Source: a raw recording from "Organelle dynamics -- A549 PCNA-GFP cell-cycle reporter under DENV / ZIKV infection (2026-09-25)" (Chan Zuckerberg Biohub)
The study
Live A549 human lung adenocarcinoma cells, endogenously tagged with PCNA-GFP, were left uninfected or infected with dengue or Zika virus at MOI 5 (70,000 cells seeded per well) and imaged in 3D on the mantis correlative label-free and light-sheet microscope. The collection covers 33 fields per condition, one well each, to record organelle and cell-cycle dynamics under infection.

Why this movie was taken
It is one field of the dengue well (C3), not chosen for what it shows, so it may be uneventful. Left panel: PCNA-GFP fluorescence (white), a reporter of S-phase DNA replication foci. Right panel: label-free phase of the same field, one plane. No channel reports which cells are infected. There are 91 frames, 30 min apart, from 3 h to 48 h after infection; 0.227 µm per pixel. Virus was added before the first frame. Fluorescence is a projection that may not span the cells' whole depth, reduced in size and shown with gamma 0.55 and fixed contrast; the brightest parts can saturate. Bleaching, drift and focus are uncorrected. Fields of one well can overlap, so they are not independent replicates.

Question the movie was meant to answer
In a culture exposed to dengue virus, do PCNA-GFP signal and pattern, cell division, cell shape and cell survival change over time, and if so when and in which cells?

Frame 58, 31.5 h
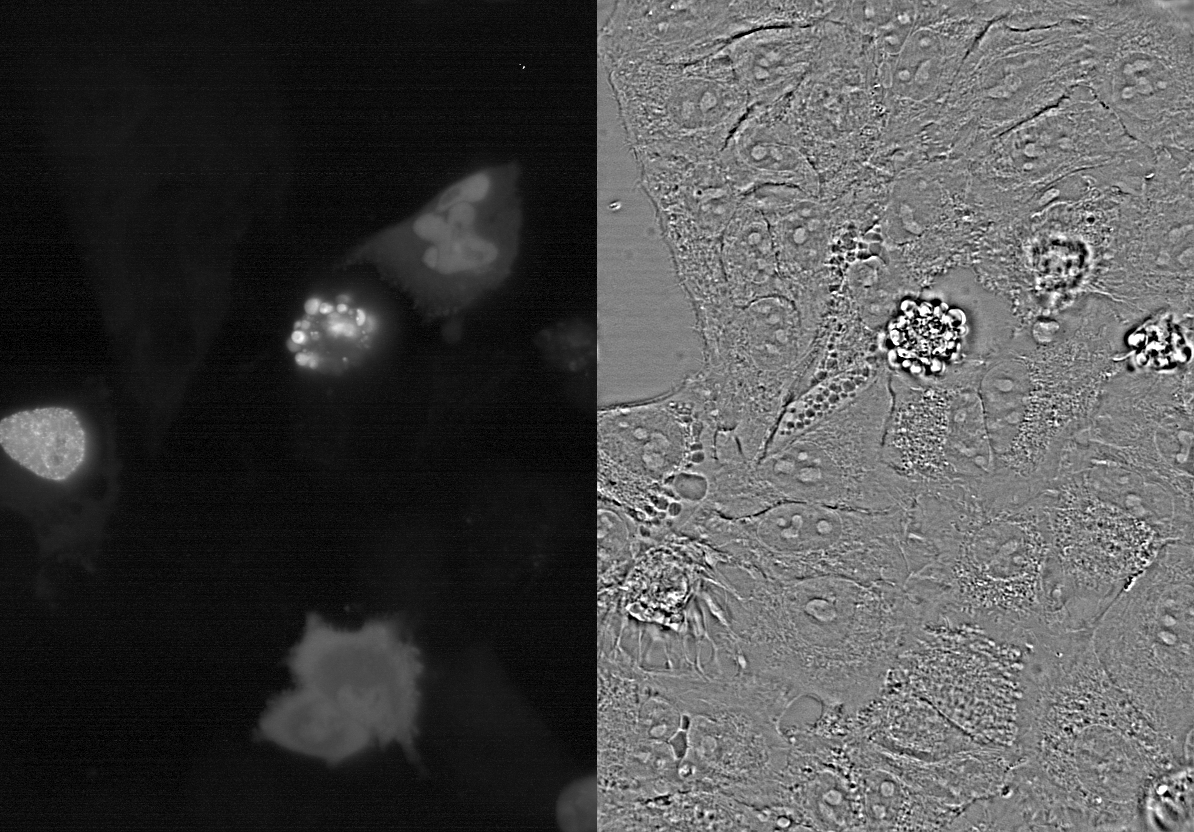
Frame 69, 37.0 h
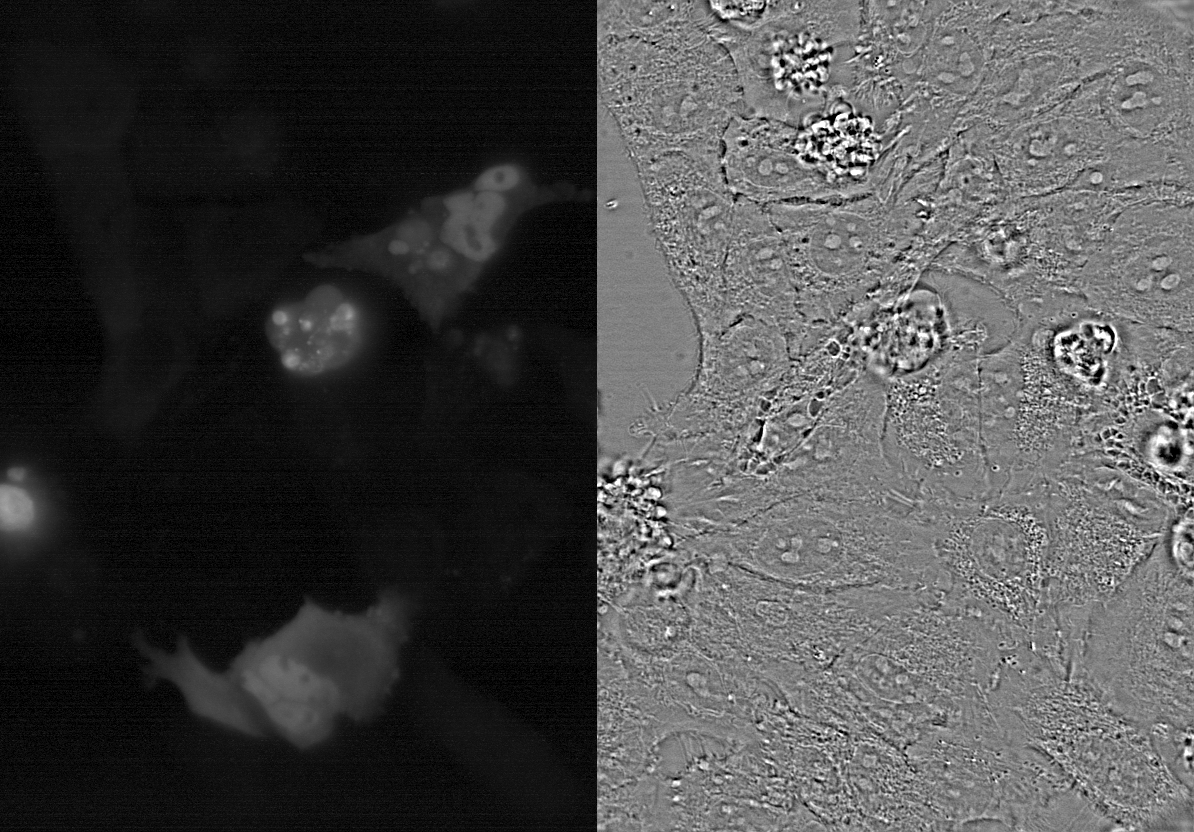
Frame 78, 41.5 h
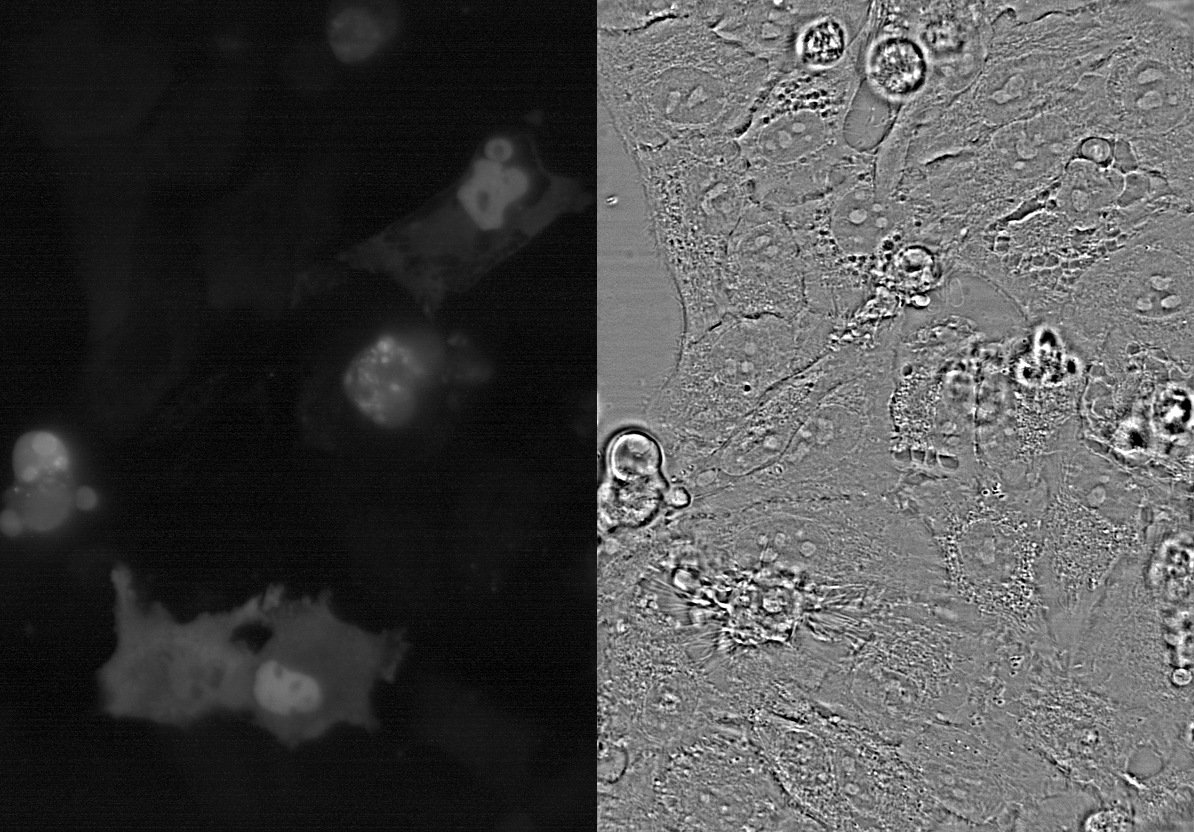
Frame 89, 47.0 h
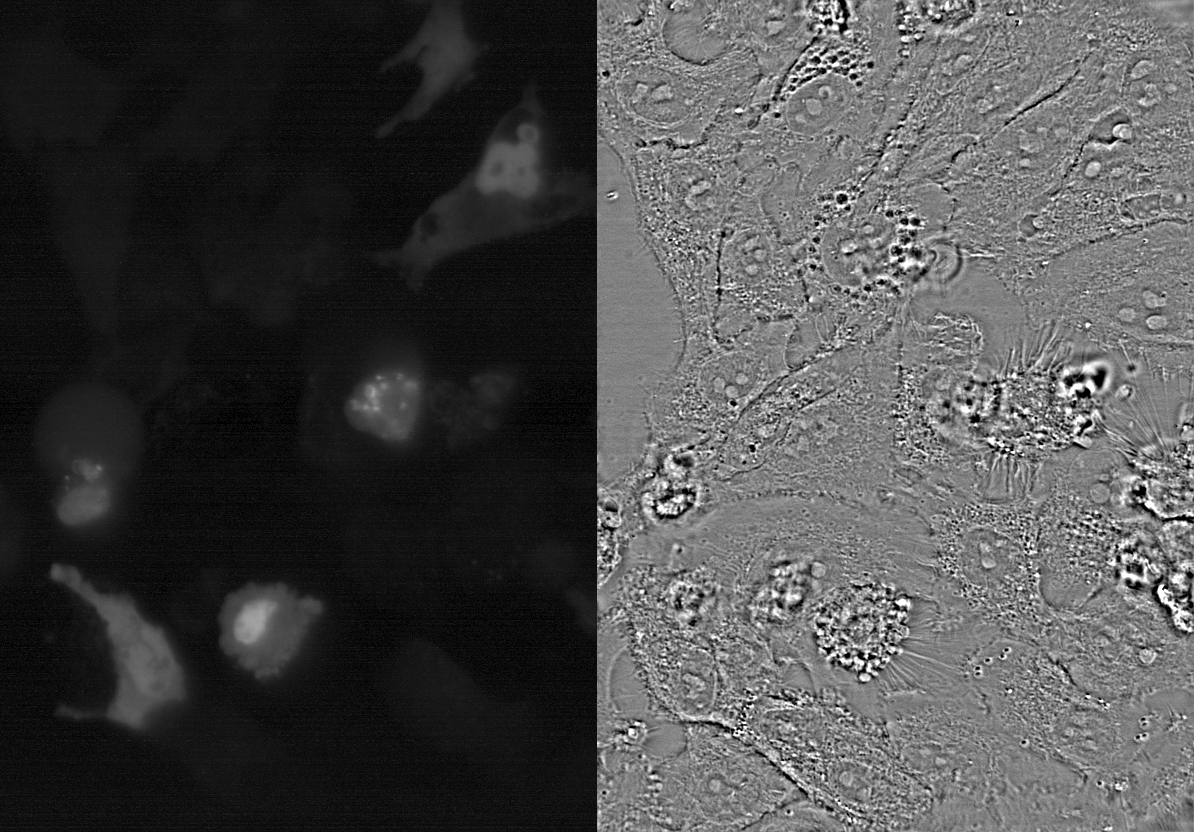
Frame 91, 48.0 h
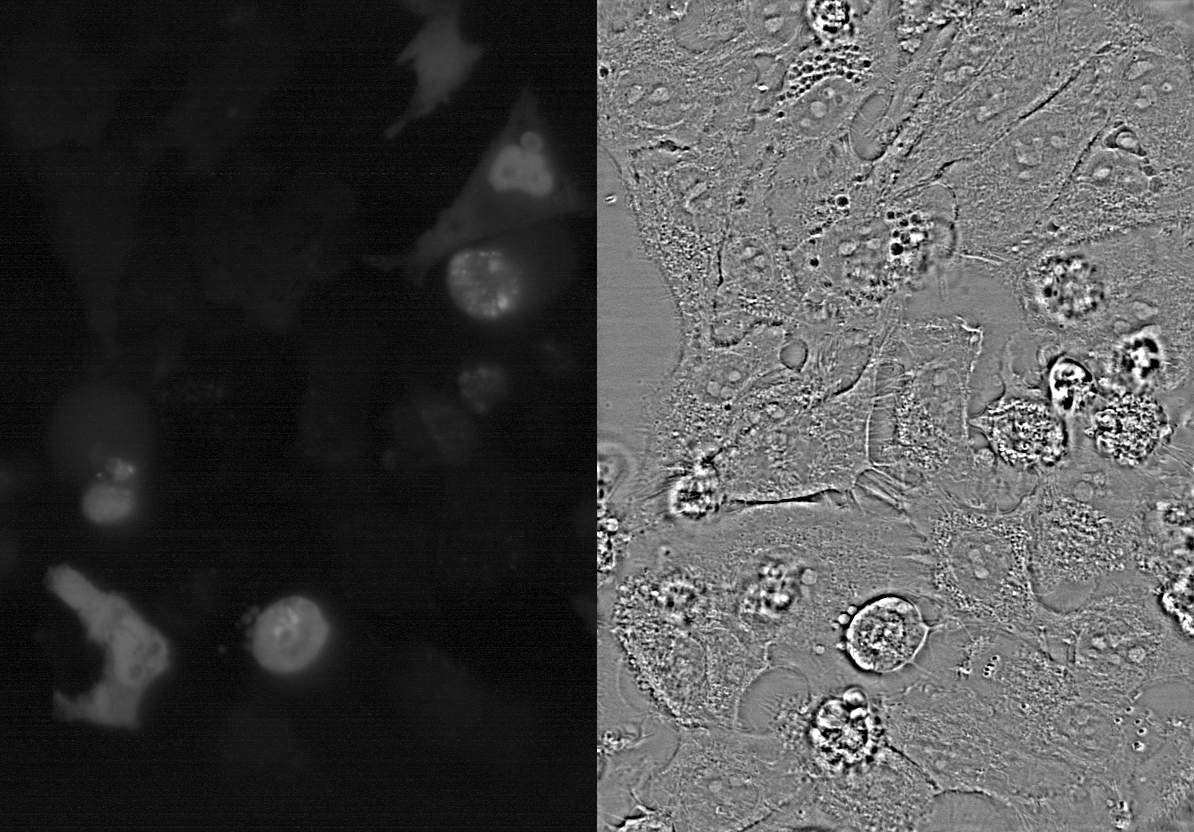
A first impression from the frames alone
A spread interphase cell abruptly loses nuclear PCNA enrichment and survives at least 6.5 h. Seen: this cell's nucleus is jagged and brighter than its cytoplasm at 39.0-40.0 h and still enriched at 41.0 h, but PCNA is almost even across the cell at 41.5-42.5 h. A faint nucleus with nucleolar shadows returns by about 43.5-44 h, yet enrichment barely recovers by 48.0 h. The cell neither rounds nor divides, and its adjacent sister keeps its nuclear signal. Inference: rupture of a deformed envelope followed by poor resealing or import is more likely than mitosis. Pore failure, active export or early death remain possible. The ragged outline beforehand suggests mechanical strain or weak lamina.

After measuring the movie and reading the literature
Misshapen nucleus abruptly leaks; touching neighbour collapses simultaneously
In one cell of a dengue-exposed culture, a misshapen nucleus lost its PCNA enrichment within half an hour and only partly regained it over the next 6.5 hours; a touching neighbour collapsed in the same half hour, but whether that caused the leak is untested.

What is missing comes first. Rupture needs an envelope or NLS marker and the raw 3D stack; cause needs faster imaging and a count of collapses beside cells that do not leak; a role for dengue needs viral antigen. None was available or done, so rupture and its trigger are inferences from one cell.

PCNA is normally concentrated in the interphase nucleus. The left daughter of a division near 30.5 h has a lobed, ragged nucleus for hours. Between 41.0 and 41.5 h its nuclear signal halves and its cytoplasm brightens; the nuclear-to-cytoplasmic ratio falls from 2.9 to 1.1, then to about 0.8. The adjacent sister's nucleus is unchanged. Nucleolar shadows persist and the cell does not round. The nuclear outline returns from about 43.5 h, but the ratio stays near 1.1-1.5 to 48 h. The first reader's observation is confirmed.

Projection cannot be excluded as a contributor. Total GFP rises 29% and the cell spreads 38%, so depth or focus sampling changed locally, and a flattened nucleus looks dimmer in projection. It is an unlikely whole explanation, because cytoplasmic signal rises and enrichment stays low for 6.5 h.

The phase panel shows something new. In the same interval a PCNA-dim neighbour, flat at 41.0 h, retracts into a rough mass overlapping the index cell's upper edge. It is the only texture onset within 120 px (27 um) in 35 frames, though that calculation was made after seeing the coincidence, and a small arm was already extending at 41.0 h.

Counts weigh against a general rule. Four leaking cells were recognised in six movies, all with misshapen nuclei, and simultaneous collapse was seen in 1 of 4. The top cell of this field leaks at 23.5 h, before a nearby collapse at 24.0 h, and refills by 24.5 h. The uninfected cell leaks at 16.5 h with no visible death beside it, partly refills, and shows replication foci at 19.0 h. The Zika cell leaks in steps beside cells already dead. The uninfected case shows that dengue is not required for this kind of leak; rates were not compared.

Rupture and repair read from loss and return of a nuclear reporter is established (PMC8657813), and curvature with fast strain favours rupture, with A549 among the cells studied (PMC8928808). Virus-linked nucleoporin loss (PMC7354628) might slow refilling, untested. The record has no paper. What remains possibly new is one coincidence between a neighbour's collapse and a leak; I give it as cause about one chance in four or less.

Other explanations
1. Spontaneous rupture of a lobed nucleus, neighbour collapse coincidental: about 50%, favoured by 3 of 4 leaks having no simultaneous collapse.
2. Rupture triggered by the neighbour's collapse, by pull or by rapid spreading and flattening into the freed space: about 30%; these two versions cannot be separated.
3. Focus, projection or overlying cytoplasm as the whole cause: about 8%. For: projection may not span the cell, total rises 29%, cell flattens. Against: sister sharp and unchanged, cytoplasm brightens, enrichment stays low for 6.5 h. Decisive test (raw stack) not available.
4. Pore damage or altered import/export without rupture: about 6%. Dengue and Zika reduce nucleoporins in Huh-7 (PMC7354628). N/C below 1 could fit export, but chromatin and nucleolar volume exclusion in a flat nucleus could also give it. A one-frame loss fits rupture better. It could contribute to poor refilling.
5. Early death: 3%. The cell spreads, moves and keeps GFP, but fate after 48 h is unknown.
6. Mitosis or slippage: 3%. No rounding, nucleoli persist, division about 11 h earlier.

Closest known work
Nearest: PMC8657813 (opened, passages): transient interphase nuclear envelope ruptures in HT1080 cells under compressive actin forces, scored as abrupt drops of nuclear mCherry-NLS with cytoplasmic rise and refilling. Same class of event and readout; differs in reporter, cell line, sampling (5 min) and no dying neighbour or virus in the passages read.
PMC8928808 (opened, passages): A549 and other cells; high nuclear curvature and strain rate dilute lamina and favour rupture. Same cell line and a fitting mechanism; uses pipettes, pores and culture, not neighbour collapse, in the passages read.
PMC7354628 (opened, passages): dengue and Zika reduce nucleoporins in Huh-7; no abrupt leak in the passages read.
PMC13618999 (review, opened, passages): rupture and resealing; 'neighbo' and 'stretch' returned no passage.
PMC7529418 (abstract only): spontaneous ruptures in cultured cells.
PMC7810754 (abstract only): neighbours extend lamellipodia during apoptotic extrusion; no nuclear rupture mentioned.
Left as new: only the single coincidence of a leak with collapse of a touching cell.

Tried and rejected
Automatic searches for sudden nuclear loss returned mostly mitoses, deaths, S-to-G2 transitions and debris; a selection was checked by eye. The second filter missed the index event, so no rate is given. The top-cell ROI at frame 46 (N/C 1.26) missed the nucleus and is discarded. The texture detector flags any new rough patch, so its 56 onsets in the main movie are not all deaths. Not done: measuring how many of those collapses touch a GFP-positive cell that does not leak; most neighbours are too PCNA-dim to score. That denominator is needed for any causal claim. A dengue-specific reading was dropped because the uninfected field has the same kind of event.

